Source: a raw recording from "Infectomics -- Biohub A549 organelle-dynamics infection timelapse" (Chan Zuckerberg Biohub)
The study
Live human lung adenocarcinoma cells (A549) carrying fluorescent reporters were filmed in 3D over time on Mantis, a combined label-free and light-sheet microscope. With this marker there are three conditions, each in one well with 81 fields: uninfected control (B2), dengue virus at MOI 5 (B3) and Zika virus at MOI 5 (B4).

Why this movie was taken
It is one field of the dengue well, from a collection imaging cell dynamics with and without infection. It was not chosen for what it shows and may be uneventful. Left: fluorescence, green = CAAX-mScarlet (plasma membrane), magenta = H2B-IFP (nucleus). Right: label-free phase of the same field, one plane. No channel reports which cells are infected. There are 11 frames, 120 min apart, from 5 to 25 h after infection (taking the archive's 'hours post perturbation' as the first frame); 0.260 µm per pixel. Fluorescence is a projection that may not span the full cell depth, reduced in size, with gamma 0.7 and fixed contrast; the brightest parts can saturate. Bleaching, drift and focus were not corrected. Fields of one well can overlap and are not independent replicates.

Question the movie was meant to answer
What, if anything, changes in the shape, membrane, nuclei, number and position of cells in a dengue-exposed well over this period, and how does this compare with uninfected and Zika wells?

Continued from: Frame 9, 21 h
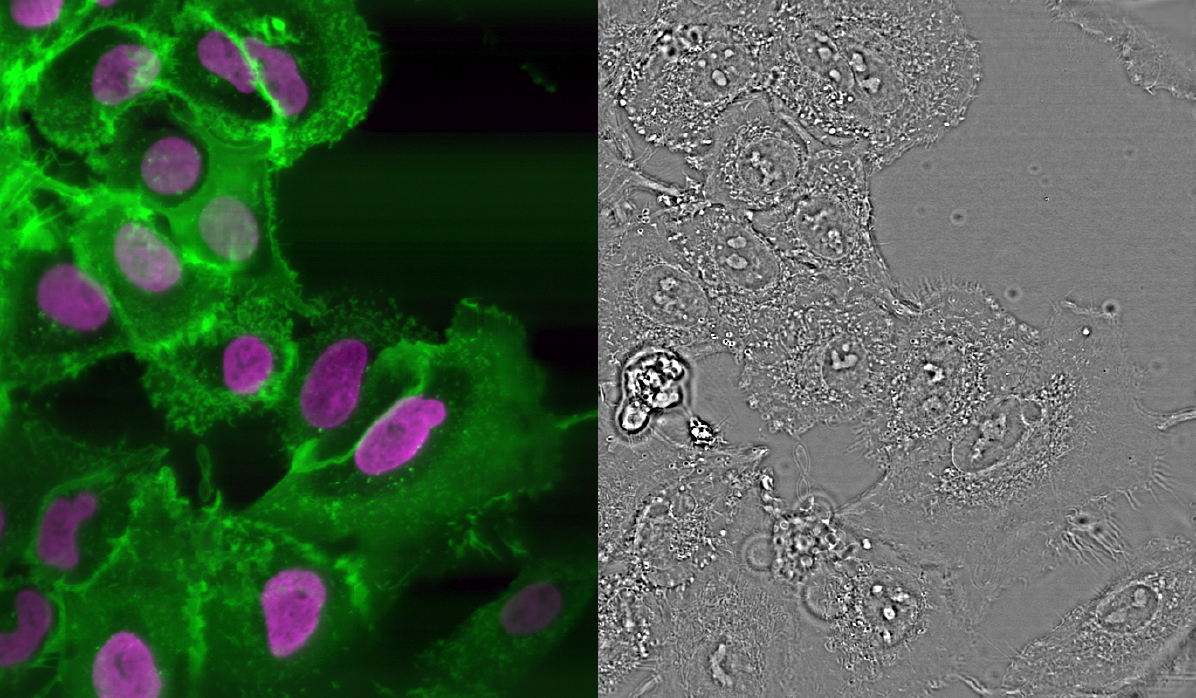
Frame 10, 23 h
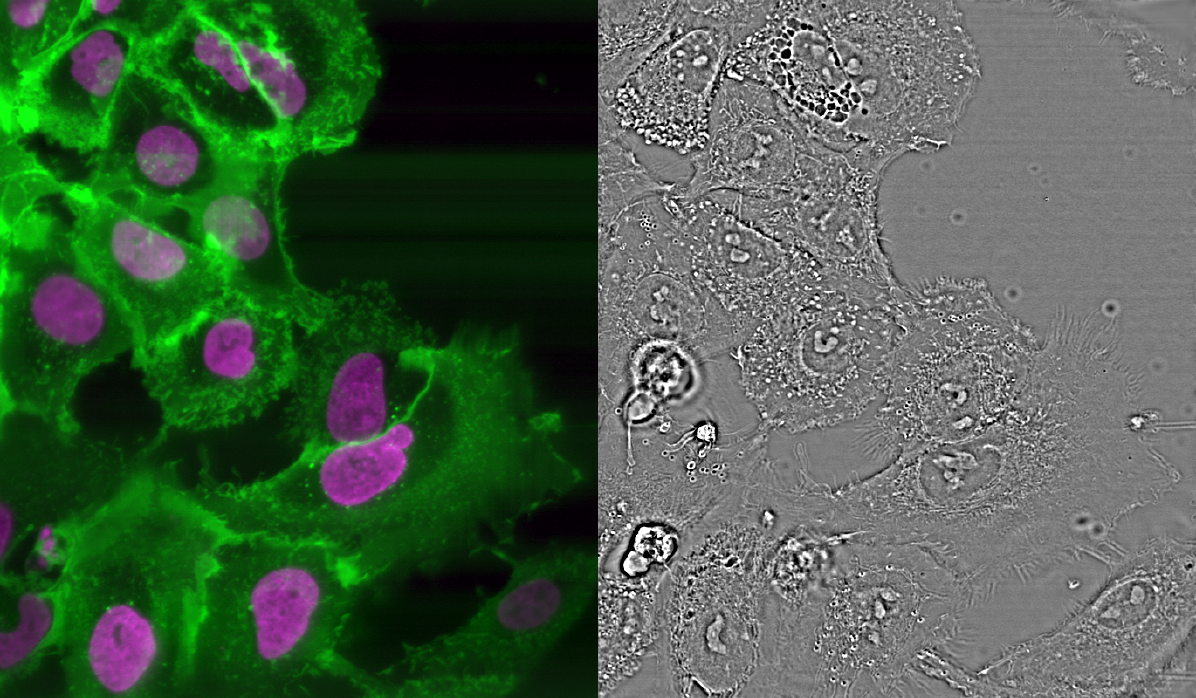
The well loses another cell that can be followed, while one neighbour becomes vacuolated. Below the cluster, the cell with the lobed, budded nucleus, still intact at 21 h, has collapsed into refractile blebs around small H2B clumps. Chromatin fragmentation with blebbing fits apoptosis, apparently completed within two hours. This cell is one of the two probable daughters of the 13–15 h division, and its nucleus was misshapen from the start, so a faulty mitosis is a possible cause alongside dengue; its curved-nucleus sister at the field edge is still intact. Three probable deaths since about 17 h is more than chance alone might bring, but infection status is unknown. In other work A549 cells fully infected with dengue-2 at the same MOI still looked like mock at 28 h (PMC3966871).

In the top group, dark, sharply bordered vacuoles now crowd around one nucleus in phase. They are probably fluid-filled, perhaps swollen endosomes, lysosomes or ER. The H2B nuclei there stay intact, so this is stress or altered trafficking rather than proven death. Similar vacuoles form in an uninfected cell at this age, so they are not dengue-specific.

Survivors keep rearranging. The cell at the cluster's left has spread, narrowing the gap beneath it to a rounded hole. The large cell has pulled its budded nucleus back against its neighbour's, leaving retraction fibres at its former front. The tip cell's nucleus is notched again, so its smoothing was temporary.

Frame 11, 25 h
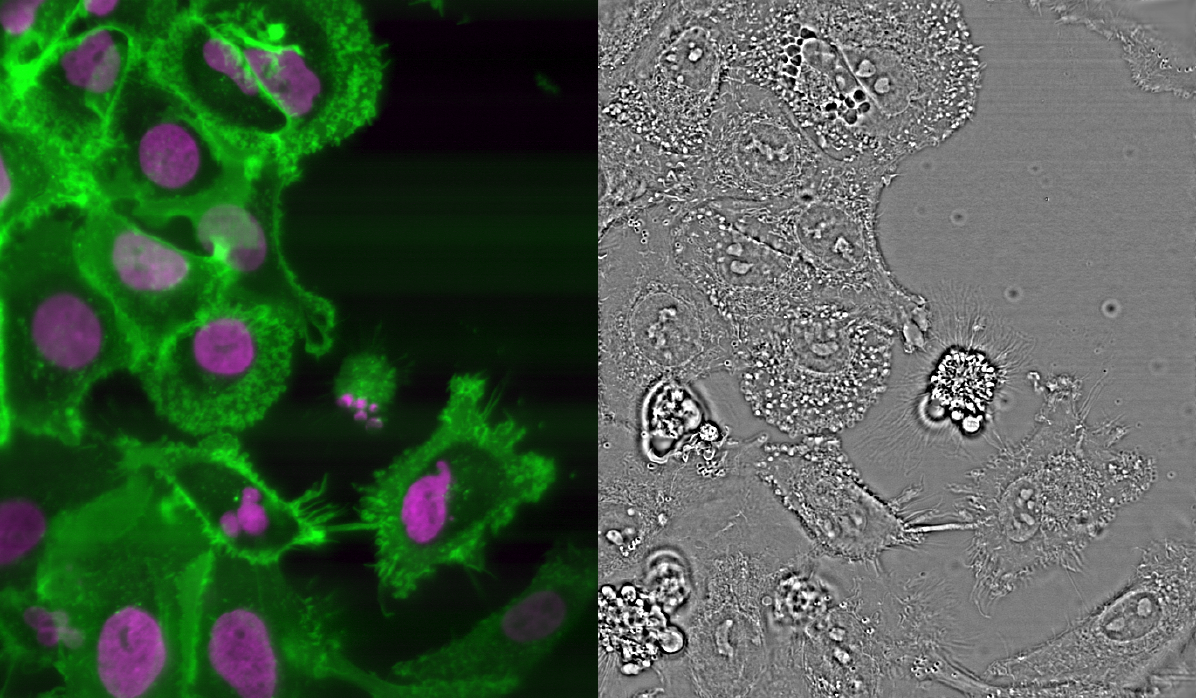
The system now splits between death and proliferation. The large cell's upper neighbour, spread with a smooth nucleus at 23 h, has probably died by apoptosis: at its site a shrunken, granular, blebbing body sits among radial retraction fibres, with its H2B in separate round clumps. The cell at the lower left edge has probably died too, since its curved nucleus has given way to a large mass of refractile blebs and faint, clumped H2B. It is the sister of the cell that fragmented by 23 h, so both probable products of the 13–15 h division died about ten hours after it. Shared damage from that mitosis is as plausible as dengue killing.

The large cell has very likely divided within the same two hours. Two smaller cells with spiny CAAX-marked margins now flank its former position, joined by a thin strand that could be a late intercellular bridge or a retraction fibre. Their nuclei together carry close to its former H2B signal, split about two to one between a tailed nucleus and a smaller three-lobed one. This suggests uneven chromosome segregation, though mitosis itself was not captured.

The notched nucleus above them is smooth again. In the top group the vacuoles are fewer but larger and cover nearly the same area, about 60 µm², so they have probably fused rather than resolved, while CAAX-rich bodies have gathered over the nuclei.

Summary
A549 cells crawl by extending thin lamellae and thick CAAX-rich ruffles, then drawing the nucleus and rear forward. They hold changing contacts, and their nuclei deform and often recover. From 5 to 15 h these dengue-exposed cells behaved like an active epithelial line. A rounded cell in mitosis at 5 h very likely became two by 7 h; a top-group cell rounded up by 7 h and became two daughters by 9 h, whose nuclei had enlarged by 11 h. The large, budded-nucleus cell crawled up to the cluster, and the base cell advanced, then flattened by 15 h. Further divisions followed, one below the cluster at 13–15 h and one at the upper edge by 17 h.

Deaths then appeared. An H2B-poor cell was probably replaced by refractile beads at 17 h. The base cell collapsed into blebs at 19 h, and its remains looked secondarily necrotic at 21 h as neighbours moved in. The two sisters of the 13–15 h division were lost in turn, one fragmented by 23 h and the other by 25 h, when the large cell's upper neighbour had also died. The large cell very likely divided between 23 and 25 h. Many cells stayed spread with intact nuclei and nucleoli.

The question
This movie answers partly. Migration, spreading and division continued, with the clearest divisions at 5–9 h. From 17 h about five cells probably died, with blebbing, shrinkage and, where H2B could be seen, condensed or clumped chromatin; 19, 23 and 25 h show this best. Division and movement across the field edge outweighed losses: about 13 H2B-marked cells were in view at 5 h and about 17 intact nuclei at 25 h. Against other wells, strongly refractile material in phase rose late here (about 450 µm² averaged over 11–17 h, 2,200 µm² at 25 h), in a second dengue field (100 to 1,500) and in one Zika field (450 to 1,900), but stayed at 200–400 µm² at 25 h in three uninfected fields. Uninfected cells also die: one has fragmented H2B at 25 h. So late death is probably commoner with virus, but this is one well per condition, the main field is sparser than the controls, and no marker shows infection. It is also early: A549 cells fully infected with dengue-2 at MOI 5 looked like mock at 28 h in other work (PMC3966871). Vacuoles and budded or lobed nuclei occur in uninfected fields too.

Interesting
1. Misshapen nuclei went with divisions. The large cell carried a nuclear bud through most of the film, and at 25 h its two probable daughters shared its H2B about two to one, one nucleus tailed, the other three-lobed. The 13–15 h division gave a lobed and an elongated daughter, and both died about ten hours later. Faulty mitosis could therefore explain some deaths without virus. Bud persistence and the sister deaths are fairly sure, uneven segregation less so. Imaging every 5 min, with lamin B1 and γH2AX staining, would test this.

2. Short protrusions studding the margin preceded recovery in the tip cell (5–7 h) but death in the base cell (17–19 h). This may be a reversible contractile state that sometimes becomes apoptosis; confidence is low, with two cells. A live caspase-3 reporter, with and without ROCK inhibition, would separate the outcomes.

3. In the top group, CAAX-rich bodies beside one nucleus lay over small dark vacuoles at 13–17 h, and large vacuoles ringed the neighbouring nucleus at 23–25 h. They could be swollen endosomes or macropinosomes. An uninfected cell also formed vacuoles at 23–25 h, so dengue is not required. Dextran uptake, LAMP1 and dengue NS3 staining, alongside control wells, would test this.

